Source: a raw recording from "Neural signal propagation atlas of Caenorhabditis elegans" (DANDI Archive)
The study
The authors stimulate single head neurons one at a time in immobilized, awake C. elegans while imaging calcium across the head, to measure how activity passes between neurons and compare this with the anatomical wiring.

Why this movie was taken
It is one of many recordings (113 wild-type-background animals), not chosen for what it shows, so it may be uneventful. Young adult, strain AML462, with nuclear GCaMP6s (brighter = more calcium) and the light-activated actuator GUR-3/PRDX-2 throughout the neurons. Small spots are neuronal nuclei; much larger blobs are probably not neurons. Left: fluorescence, fixed contrast. Right: dF/F against the first 7 s, orange up, blue down, saturating at ±94%, each frame averaged with the one before. Two-photon stimulation is aimed at RMDVR at 7.3 to 7.8 s; a ring (34% from left, 49% from top of each panel) marks the aim from 3 s before and is red during the pulse. A flash only during the pulse may be artefact. 119 frames, 2 volumes/s, 0 to 58.99 s. Each frame is a maximum projection of about 25 planes, so depth is lost. No motion or bleaching correction; movement gives paired orange and blue edges. Scale not recorded; the view may be rotated or mirrored.

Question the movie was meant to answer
Does calcium change in the targeted neuron or in other head neurons after the pulse, and if so where, when and in which direction?

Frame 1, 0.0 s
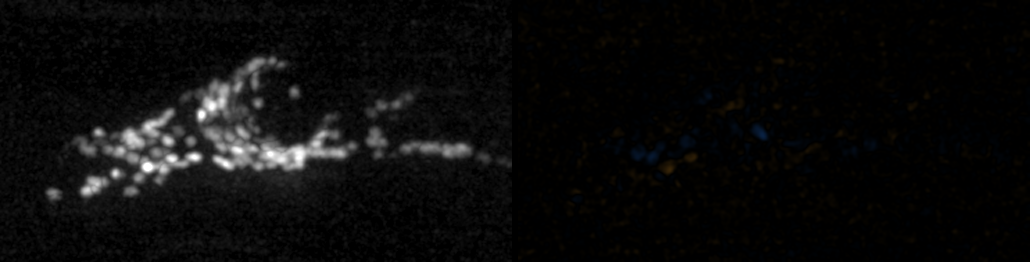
The head nervous system of this worm is at rest in the experimental sense, with spontaneous activity but no stimulus yet. GCaMP6s in the nuclei reports each neuron's calcium, smoothed relative to events at its membrane. The nuclei form a tapering anterior group, probably toward the nose, then a crowded arc and band that are likely the ganglia around the nerve ring, where most head synapses lie. The single file trailing away is probably ventral cord motor neurons.

The target, RMDVR, is known from other work as a cholinergic motor neuron that drives head muscles during bending, is coupled to other RMD cells by synapses and gap junctions, and can hold plateau potentials. Light should act through PRDX-2 and GUR-3 to depolarise it, and the question is whether calcium rises there and whether partners are excited or inhibited.

At present most nuclei sit close to their pre-stimulus mean. One nucleus among the ganglia behind the target site is modestly below it, so its calcium may rise later in the baseline, though a small shift could do the same. The weak dim and bright neighbours in the anterior group look more like movement. Uneven resting brightness partly reflects expression, so it cannot rank activity.

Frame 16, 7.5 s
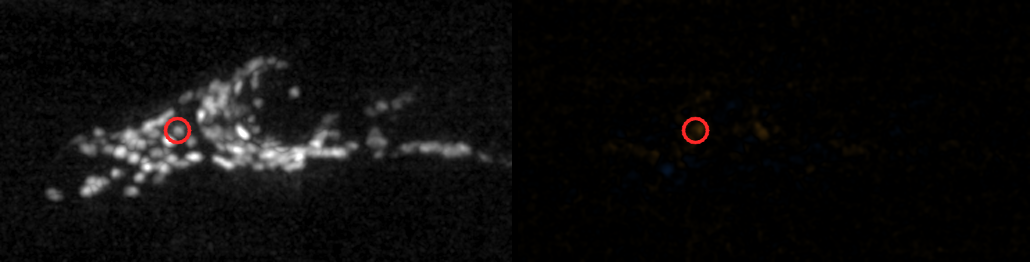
Light is now reaching RMDVR, but a calcium response cannot yet be claimed. Its dim nucleus stays within about 13% of its mean through the baseline, then jumps by about 65% in the single volume taken during the pulse. A jump that large within half a second is too fast for this pathway: PRDX-2 and GUR-3 must first open a depolarising conductance, and nuclear GCaMP6s follows calcium entry with a lag. In other animals of this dataset a similar flash appears during the pulse even in targets that show no later response, so it is probably stimulation light. Only a rise that outlasts the pulse would count.

A neuron in the row of anterior nuclei flanking RMDVR is just beginning to brighten, by about 20%, but one volume so close to its own noise cannot be called a response.

Before the pulse the network shows no convincing spontaneous event. The elongated nucleus behind the target is low for the first second, then flickers around its mean, dipping again at 6.5 s. The anterior group's dim and bright patches reverse between volumes in the same way, so both look like sampling of slightly moving tissue rather than calcium.

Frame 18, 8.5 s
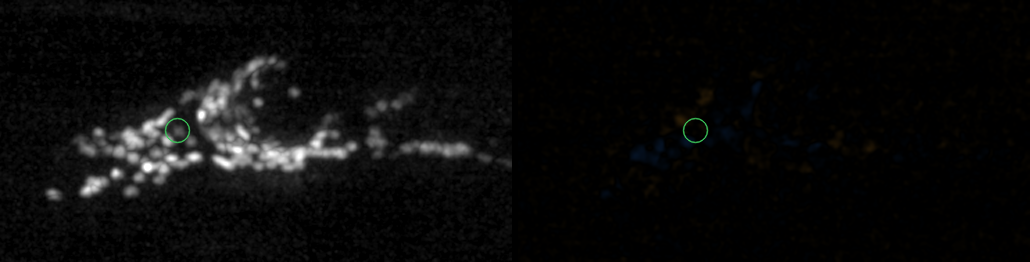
RMDVR shows no lasting calcium rise in the first second after the pulse. Its flash shrinks to about 25% above baseline at 8.0 s and is gone at 8.5 s. Nuclear GCaMP6s takes longer than that to decay, so stimulation light explains the blip better than a calcium transient. A slower response, as the PRDX-2/GUR-3 pathway engages, remains possible.

A neuron in the row of anterior nuclei flanking RMDVR is behaving differently: its nucleus rises during the pulse and keeps climbing, to about a third above baseline by 8.5 s. This is the earliest candidate response. It could be a partner of RMDVR, a cell caught by the edge of the stimulation light, or a coincident spontaneous event; a rise this modest needs to persist before it is accepted.

Elsewhere, several anterior nuclei dim together while neighbours brighten, and the elongated nucleus behind the target slips back to about its mean. These mixed changes fit sampling of slightly moving tissue, not inhibition, so propagation through the ganglia is not established.

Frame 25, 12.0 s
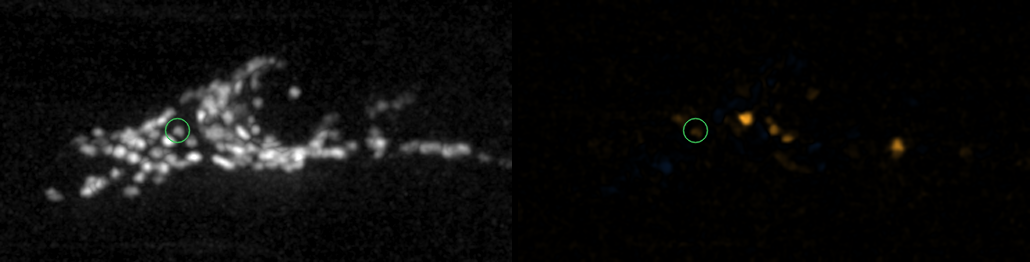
A small set of neurons has now raised its calcium, starting 2 to 3 s after the pulse. One nucleus in the ganglia just behind the target leads, rising from about 9.5 s and reaching about 2.5 times baseline by 11.0 s. The pair behind it and one neuron near the front of the ventral cord file start at 10.0 to 10.5 s, and by 12.0 s the pair has nearly doubled and the cord neuron equals the first cell. Four cells starting within about a second suggests shared drive more than a chain of relays. The gains persist without matching losses beside them, so real calcium entry is more likely than movement.

The neuron flanking RMDVR that brightened with the pulse holds at about 35 to 40% above baseline, making it a plausible early response, though direct spill of stimulation light cannot be excluded.

RMDVR begins to rise only at 11.0 to 11.5 s, 3 to 4 s after its pulse. That is slow but not disqualifying: in other animals of this dataset most targets that respond begin 1.5 to 3 s after theirs. RMDVR could therefore be depolarising directly while its nuclear calcium lags, or be recruited by the others. No convincing inhibition appears yet.

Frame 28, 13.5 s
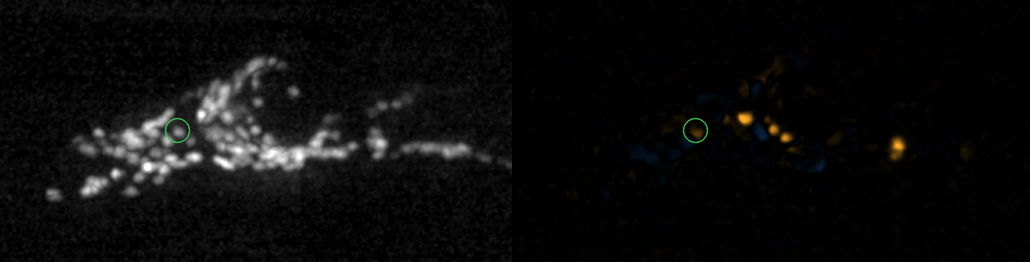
The group of neurons recruited after the pulse is holding or raising its calcium. The nucleus just behind the target has levelled off, while the pair behind it keeps strengthening and the neuron near the front of the ventral cord file reaches nearly three times baseline. A second neuron touching that one has started to rise too. Such steadiness suggests sustained depolarisation with continued calcium entry, although slow nuclear GCaMP6s decay would prolong it. In other immobilised worms, reversal interneurons such as AVA and RIM are consistently active together during fictive backing (PMC6624016); these cells could belong to such a network state, but their identities are not known here.

RMDVR is now plainly joining in, at roughly 55 to 80% above baseline from 12.5 to 13.5 s and still climbing. It lags the others by 1 to 2 s, which fits either recruitment by the network or its own slow response to the pulse.

The elongated nucleus, lying among the rising cells, is dimmer than baseline at 12.5 to 13.5 s. It flickers with the anterior nuclei, so movement contributes, but its average is starting to slide, and a true calcium fall is possible.

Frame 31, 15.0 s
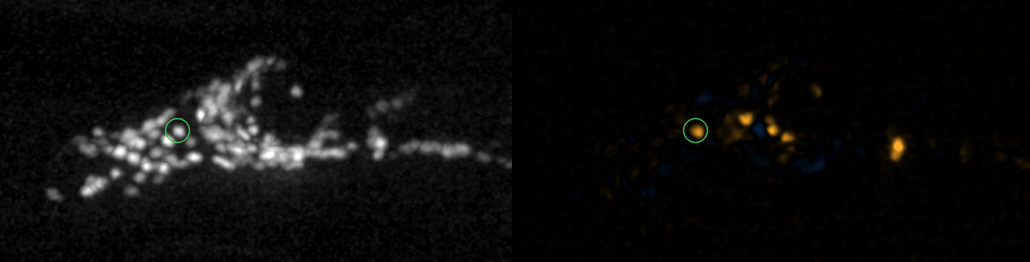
RMDVR's calcium rise is now unmistakable, reaching about 2.5 times baseline at 15.0 s, about 7 s after its pulse. Its nucleus flickers between volumes, partly because tissue movement changes how it is sampled, but the underlying climb from 11.5 s is steady and has no matching loss beside it.

So slow a ramp is compatible with direct PRDX-2/GUR-3 depolarisation: in other animals of this dataset, targeted neurons also lie flat after the pulse and then climb for several seconds. RMDVR's plateau-forming membrane could amplify it. Because other neurons rose first, excitation returning from the recruited network is the alternative, and both may act together.

The neuron near the front of the ventral cord file and the front cell of the ganglion pair keep their calcium high or rising, while the nucleus just behind the target holds. The rearmost cord nuclei begin to rise at about 14 s, probably motor neurons entering the same state. Against this, the elongated nucleus averages about a third below baseline, the first sign that one neuron may be losing activity as its neighbours gain it.

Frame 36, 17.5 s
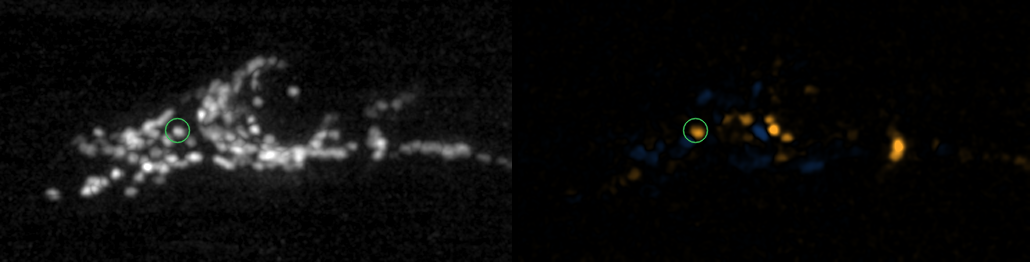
The recruited neurons are no longer moving together: some are losing calcium while others still gain it. RMDVR reaches roughly 2.5 to 3 times baseline at 15.5 to 16.5 s. Its dimmer readings at 17.0 and 17.5 s coincide with the shared flicker of the anterior nuclei, so they do not show a decline. A rise lasting several seconds is real calcium entry, whether driven by the pulse, by the network or by RMDVR's own membrane.

The nucleus just behind the target, the first of the strong risers, fades from about 2.7 to 1.9 times baseline, and the rear cell of the ganglion pair passes its peak near 15.5 s. The pair's front cell keeps climbing, and the neuron near the front of the ventral cord file stays at over three times baseline. Depolarisation has therefore probably ended sooner in some cells than in others. The isolated nucleus within the arc peaks briefly near 15.5 s, and the neuron flanking RMDVR has lost nearly all of its early rise.

The elongated nucleus now sits at about half its baseline, and a second ganglion nucleus is about a third down. Overall head fluorescence is unchanged, so bleaching cannot explain them; lost excitation or inhibition is likely.

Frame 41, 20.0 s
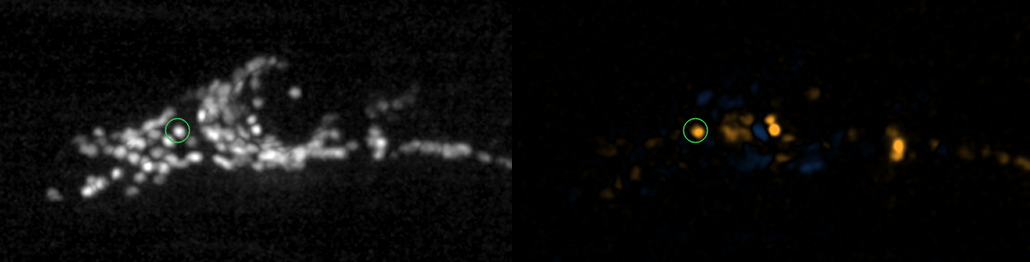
RMDVR's calcium is at its peak, about three times baseline at 18.0 to 18.5 s and again at 20.0 s, with dips between that match sampling flicker. An elevation lasting this long fits maintained drive or a plateau in RMDVR, with slow GCaMP6s decay helping; the sources cannot be isolated here.

The front cell of the ganglion pair is stronger still, at about 3.6 times baseline, and the nucleus touching it has climbed to a similar level, flickering but not retreating. The pair's rear cell falls to less than twice baseline by 20.0 s, and the first riser fades further, so membership of the active group is shifting from early to later cells. Nuclei at the front edge of the ganglia begin to rise from about 18 s. The rearmost cord nuclei have more than doubled, which makes motor neuron recruitment likely.

The elongated nucleus remains near half its baseline and another ganglion nucleus more than a third down. Both fell as the active group formed, while the head as a whole neither dimmed nor shifted sideways. Bleaching is therefore excluded, and inhibition or loss of tonic excitation in these cells is the best reading, though their partners are unknown.

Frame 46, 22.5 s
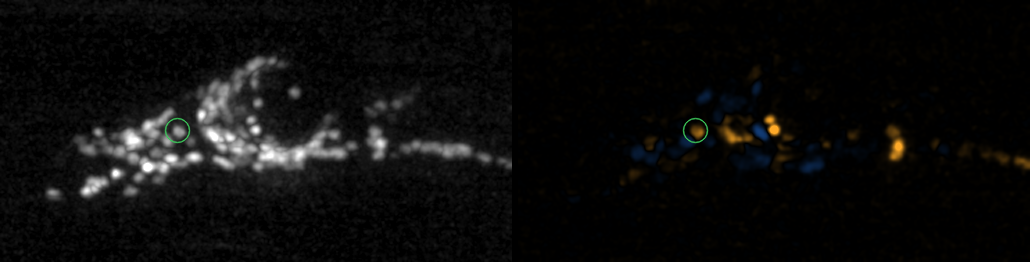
RMDVR starts to lose calcium in this interval, though it remains well above baseline. Its nucleus falls from about three times baseline at 20.0 s to about twice at 22.0 to 22.5 s. Part of the sudden step at 22.0 s is flicker shared with the anterior group, but the average is turning down. Falling network drive or the end of a plateau could explain this, with slow GCaMP6s clearance smoothing it.

The other recruited neurons do not follow RMDVR down at once. The front cell of the ganglion pair and the nucleus beside it are near their peaks, the neuron near the front of the ventral cord file stays at about three times baseline, and the nuclei at the front edge of the ganglia keep rising. Their activity does not simply track RMDVR's calcium, although a trigger from RMDVR followed by self-sustained activity would look the same.

Farther back, the rear cord nuclei reach about 2.5 times baseline with no paired loss, so motor neurons are probably recruited rather than merely displaced. The ganglion decreases deepen slightly, the elongated nucleus to below half, which continues to favour a real fall in activity in those cells.

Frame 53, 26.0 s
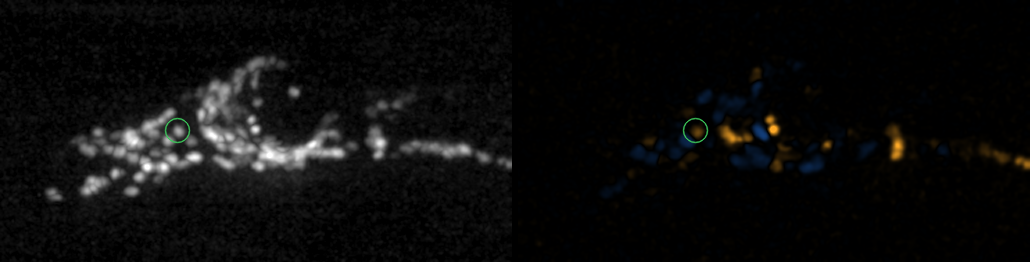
RMDVR's calcium is falling slowly, from about twice baseline at 22.5 s to about 1.6 times at 25.0 to 25.5 s, while most of the recruited network stays active. Single bright or dim volumes are flicker, so the gradual trend is more informative. Waning drive or a relaxing plateau could cause this, with slow GCaMP6s decay stretching it out.

The nuclei at the front edge of the ganglia, just behind RMDVR, reach their peak of about twice baseline around 23 s and stay high. The ganglion pair is still strong but has passed its maximum and begins to slip at about 25 s, and the neuron near the front of the ventral cord file also eases. The rearmost visible cord nuclei peak at about three times baseline near 24 s, so motor neuron recruitment is well supported. The peaks therefore move from the first ganglion cells toward later ganglion and cord neurons, as expected if one network state engages its members in sequence.

The elongated nucleus and a second ganglion nucleus stay at roughly half baseline while total head fluorescence is steady. Lasting loss of excitation, or inhibition, fits; bleaching does not.

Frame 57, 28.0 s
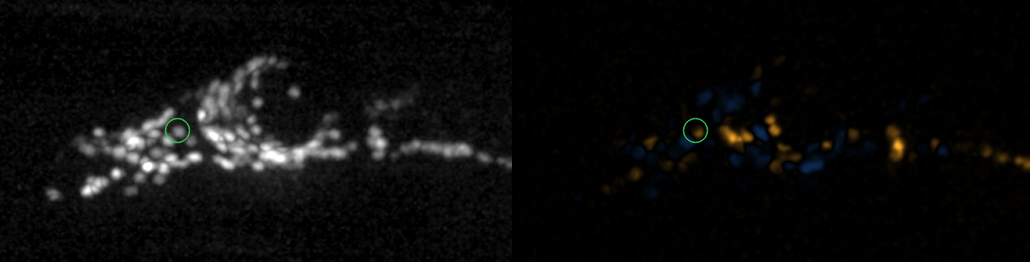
The active group is beginning to wind down while its core persists. The ganglion pair loses calcium steadily, its front cell going from nearly three times baseline at 26.0 s to little more than twice at 28.0 s. The sharp look of the step at 27.0 s owes something to flicker in the anterior group, but the downward trend continues beneath it, so waning depolarisation is likely.

RMDVR slides from about 1.8 to 1.6 times baseline, continuing its slow decline without having finished.

The nuclei just behind RMDVR and the neuron near the front of the ventral cord file hold their calcium, so excitation in at least part of the network is maintained. The rear cord nuclei are past their peak but remain more than double their baseline, still supporting motor neuron recruitment.

The elongated nucleus starts to recover, from about half baseline toward two thirds, as the ganglion pair declines. That reciprocal course is what a neuron opposed by the active group would show. A different nucleus at the front of the ganglia, so far only slightly low, is now about a quarter to a third down, so the set of neurons losing activity is changing too.

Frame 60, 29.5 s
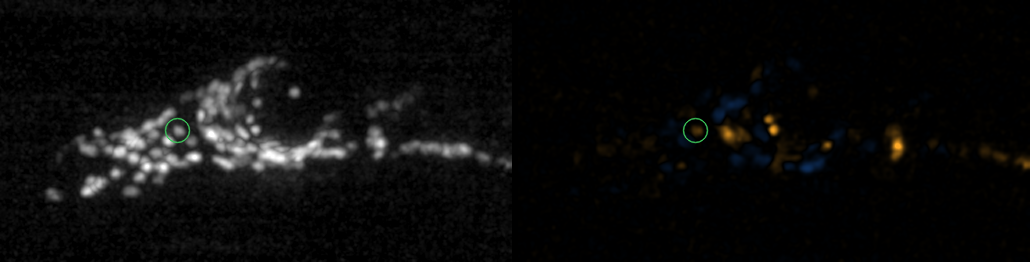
The recruited network keeps winding down gradually rather than switching off. The ganglion pair brightens a little at 29.0 to 29.5 s as the anterior flicker reverses, but its front cell is only about 2.5 times baseline, well short of its peak of more than 3.5 times near 21 s. Its depolarisation is probably waning, with nuclear calcium clearing slowly.

The nuclei just behind RMDVR hold. The rear part of that active patch looks weaker from 28.5 s, but it flickers closely with the anterior nuclei and its average does not change, so no loss of calcium is established there. The neuron near the front of the ventral cord file remains strongly elevated, near 2.5 to 3 times baseline.

RMDVR keeps about half again its baseline signal, 22 s after its pulse. Low-level network drive, a residual plateau or slow clearance could sustain this.

The elongated nucleus stays partly recovered, at about three quarters of baseline, while a second ganglion nucleus remains near half and a third at the front of the ganglia dims further. Decreases that move in different directions in different cells cannot come from bleaching; they point to changes in the activity of individual neurons.

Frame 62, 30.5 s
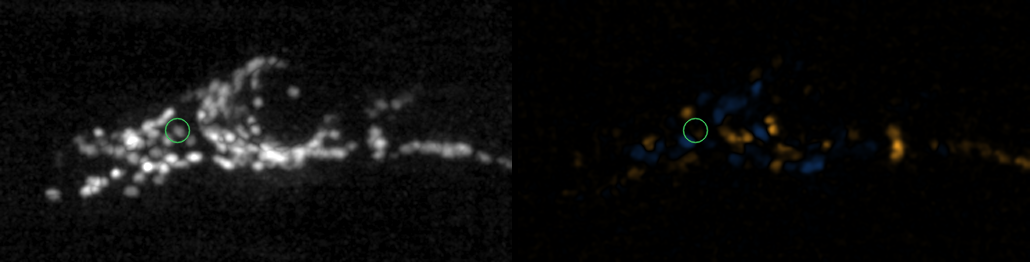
A new neuron switches on: the cell immediately beside RMDVR, at the rear end of the row of anterior nuclei, jumps to about 60 to 70% above baseline at 30.0 to 30.5 s. Its nucleus had shown only weak, unsteady excess before this. The anterior group flickers at the same moment, so the height of the step is uncertain, but it holds for both volumes and RMDVR's side shows no matching gain. Nearly 23 s after the pulse, this is not a direct response; a later phase of the network state or a separate spontaneous bout is more likely.

RMDVR dims as its neighbour brightens, to about 20% above baseline. Part of that dip is the same flicker, so what can be said is that its slow decline continues. Two adjacent cells moving in opposite directions would fit alternation between head motor neurons, but the neighbour is unidentified.

The ganglion pair is weaker again, consistent with its steady loss of calcium, and the front and rear parts of the active patch behind RMDVR trade brightness as flicker would make them. The neuron near the front of the ventral cord file stays clearly elevated and shows that network excitation continues. The nucleus at the front of the ganglia keeps dimming.

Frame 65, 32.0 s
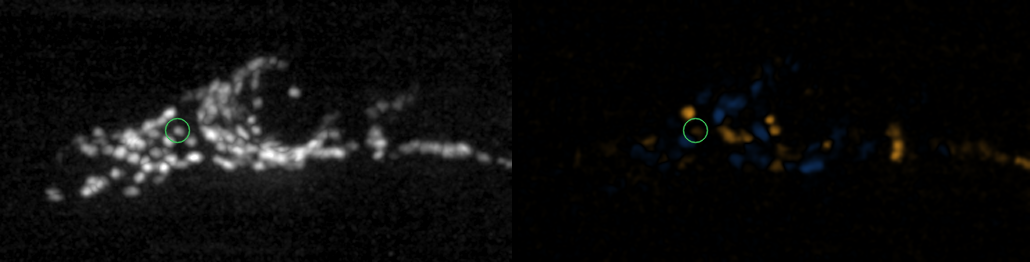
The neuron immediately beside RMDVR consolidates its rise, reaching about twice baseline at 31.5 to 32.0 s, two seconds after it switched on. It climbs without a matching loss next to it and well beyond the anterior flicker, so this is real calcium entry. A start more than 20 s after the pulse argues against a direct response.

RMDVR has not fully repolarised. It reads about 30 to 55% above baseline between 31.0 and 32.0 s, recovering from the dip at 30.5 s, which was therefore partly altered sampling. Residual depolarisation or slow clearance could account for it. The two adjacent cells are now on opposite courses, one rising as the other wanes.

The nuclei just behind RMDVR hold, and the ganglion pair is still about twice baseline but falling. Near the front of the ventral cord file the leading neuron starts to ease, while the cell touching it stays up. Network excitation therefore continues in part.

The nucleus at the front of the ganglia has dropped to about 60% of its baseline. Its slow fall over several seconds, with most nuclei steady, fits a neuron losing drive rather than bleaching.

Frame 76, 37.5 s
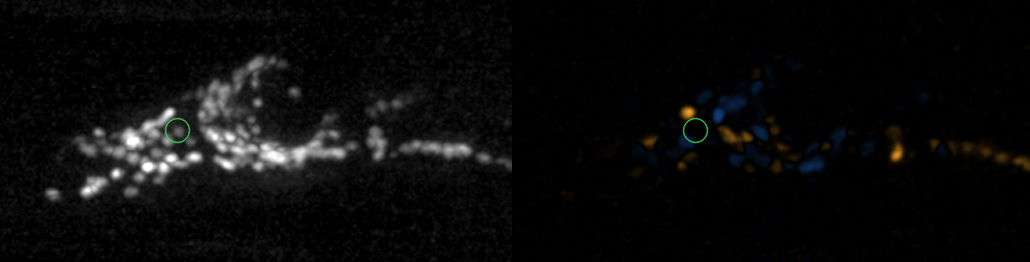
RMDVR has now returned to baseline calcium, about 28 s after its pulse. It declines gradually from 32 s and shows no excess from about 35.5 s. Because this persists through volumes with opposite anterior flicker, it is a real end to the bout, from waning drive, the end of a plateau or both.

The neuron beside RMDVR does the opposite, holding at about 2.2 times baseline throughout. The two are thus active in sequence, with a short overlap.

The ganglion pair falls from about twice baseline to roughly 1.3 times by 37.5 s. At the front of the ventral cord file, two touching neurons part company: the one that rose first loses more than half of its excess, while the other stays at more than twice baseline. The nuclei just behind RMDVR ease slightly, and the rear cord nuclei remain about double their baseline, so motor neurons are probably still engaged.

The nucleus at the front of the ganglia falls to less than half its baseline, while the elongated nucleus stays near 55 to 60%. Neither follows the head as a whole, which has lost only a few percent. Loss of activity in these neurons is therefore likely, though whether it comes from inhibition or withdrawn excitation is not shown.

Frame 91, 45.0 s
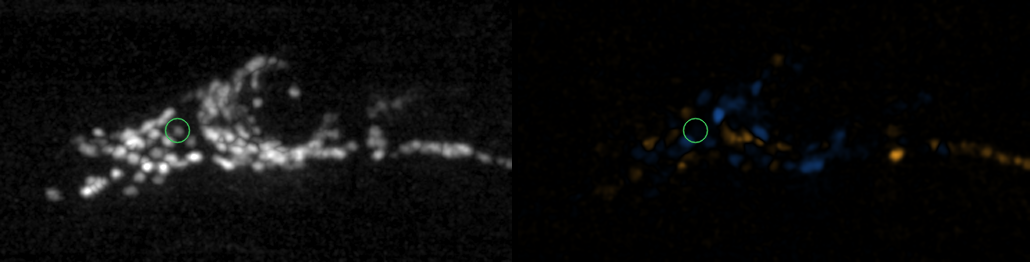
The neuron beside RMDVR, recruited at about 30 s, now loses most of its calcium. Its nucleus stays at about twice baseline through 40.0 s, begins to fall at 40.5 s and is only about 30% above baseline at 45.0 s. The fall takes several seconds and no neighbour brightens to match, so the end of a depolarised bout of about 10 s, with slow GCaMP6s clearance, is more likely than tissue shift.

RMDVR stays at or slightly below baseline. Because its neighbour stayed active after RMDVR's signal was gone, ongoing RMDVR calcium did not sustain it.

Near the front of the ventral cord file the two touching neurons diverge further. The first to rise is nearly back to baseline, while the other gains calcium again, reaching about 2.5 times baseline or more, so it is being driven afresh or has its own regenerative plateau. The nuclei just behind RMDVR stay moderately raised and the rear cord nuclei about doubled, so part of the network state persists.

The nucleus at the front of the ganglia keeps falling, to about 30% of baseline. The elongated nucleus stays near half. Bleaching across the head is only about 5 to 10%, so these are changes in particular neurons.

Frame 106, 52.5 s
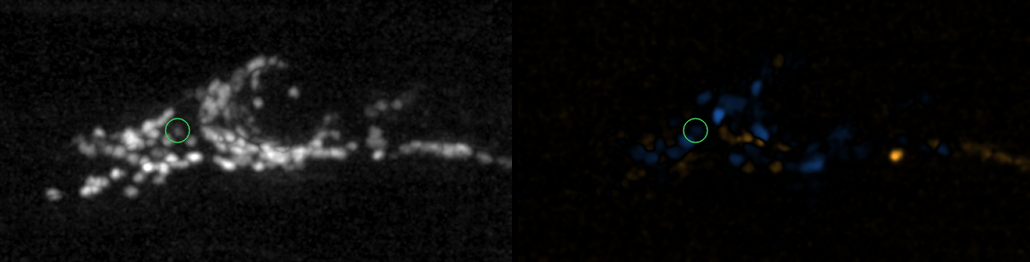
The head network has mostly settled, with one neuron near the front of the ventral cord file still strongly active. That cell is at about 2.7 times baseline, as high as at any time in its bout, while the neuron touching it returns to baseline. Its depolarisation has outlasted RMDVR's bout by more than 15 s. It probably has its own sustained input or plateau, because GCaMP6s decay cannot hold, let alone raise, a signal this long.

The neuron beside RMDVR loses its last faint excess by about 47.5 s, completing its decline. RMDVR itself ends about a quarter to a third below baseline, more than the roughly 10% drop across the head, so its resting calcium may be lower than before the pulse. The rear cord nuclei weaken but stay well above baseline, and those just behind RMDVR remain moderately raised.

The nucleus at the front of the ganglia bottoms out at about a quarter of its baseline, the largest decrease in the head, and the elongated nucleus and a second ganglion nucleus stay near half. The slight sag in other cells is what bleaching looks like here; these decreases are several times larger and nearby nuclei gain, so a lasting fall in activity is likely.

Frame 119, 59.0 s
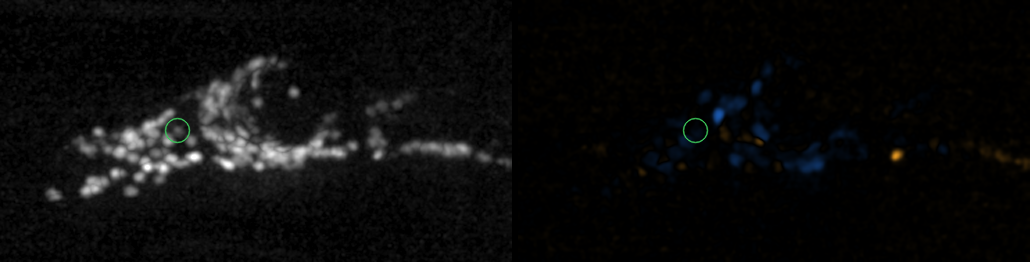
The network state that followed the pulse has largely ended, with one neuron still strongly active. That cell, near the front of the ventral cord file, stays at about 2.5 times baseline and eases only slightly by 59.0 s, so its plateau or sustained input has lasted over 45 s. The rear cord nuclei remain clearly raised and those just behind RMDVR modestly so, which fits slow repolarisation rather than a complete return to rest.

RMDVR stays about a quarter below baseline. Three ganglion nuclei also remain low, one at about a fifth of baseline and two near half, against a loss of about 10% across the head. They fell at different times in the bout, so loss of activity through inhibition or withdrawn excitation is the best reading, and bleaching is not.

Overall, RMDVR shows no prompt response beyond the flash, but a strong rise from 3 to 4 s after the pulse, peaking near three times baseline. A neuron flanking it brightened modestly with the pulse, and several ganglion and cord neurons rose at 2 to 3 s. Slow onset is normal for targeted neurons in this dataset, so RMDVR may have been driven directly. One trial cannot separate a triggered network response from spontaneous activity.

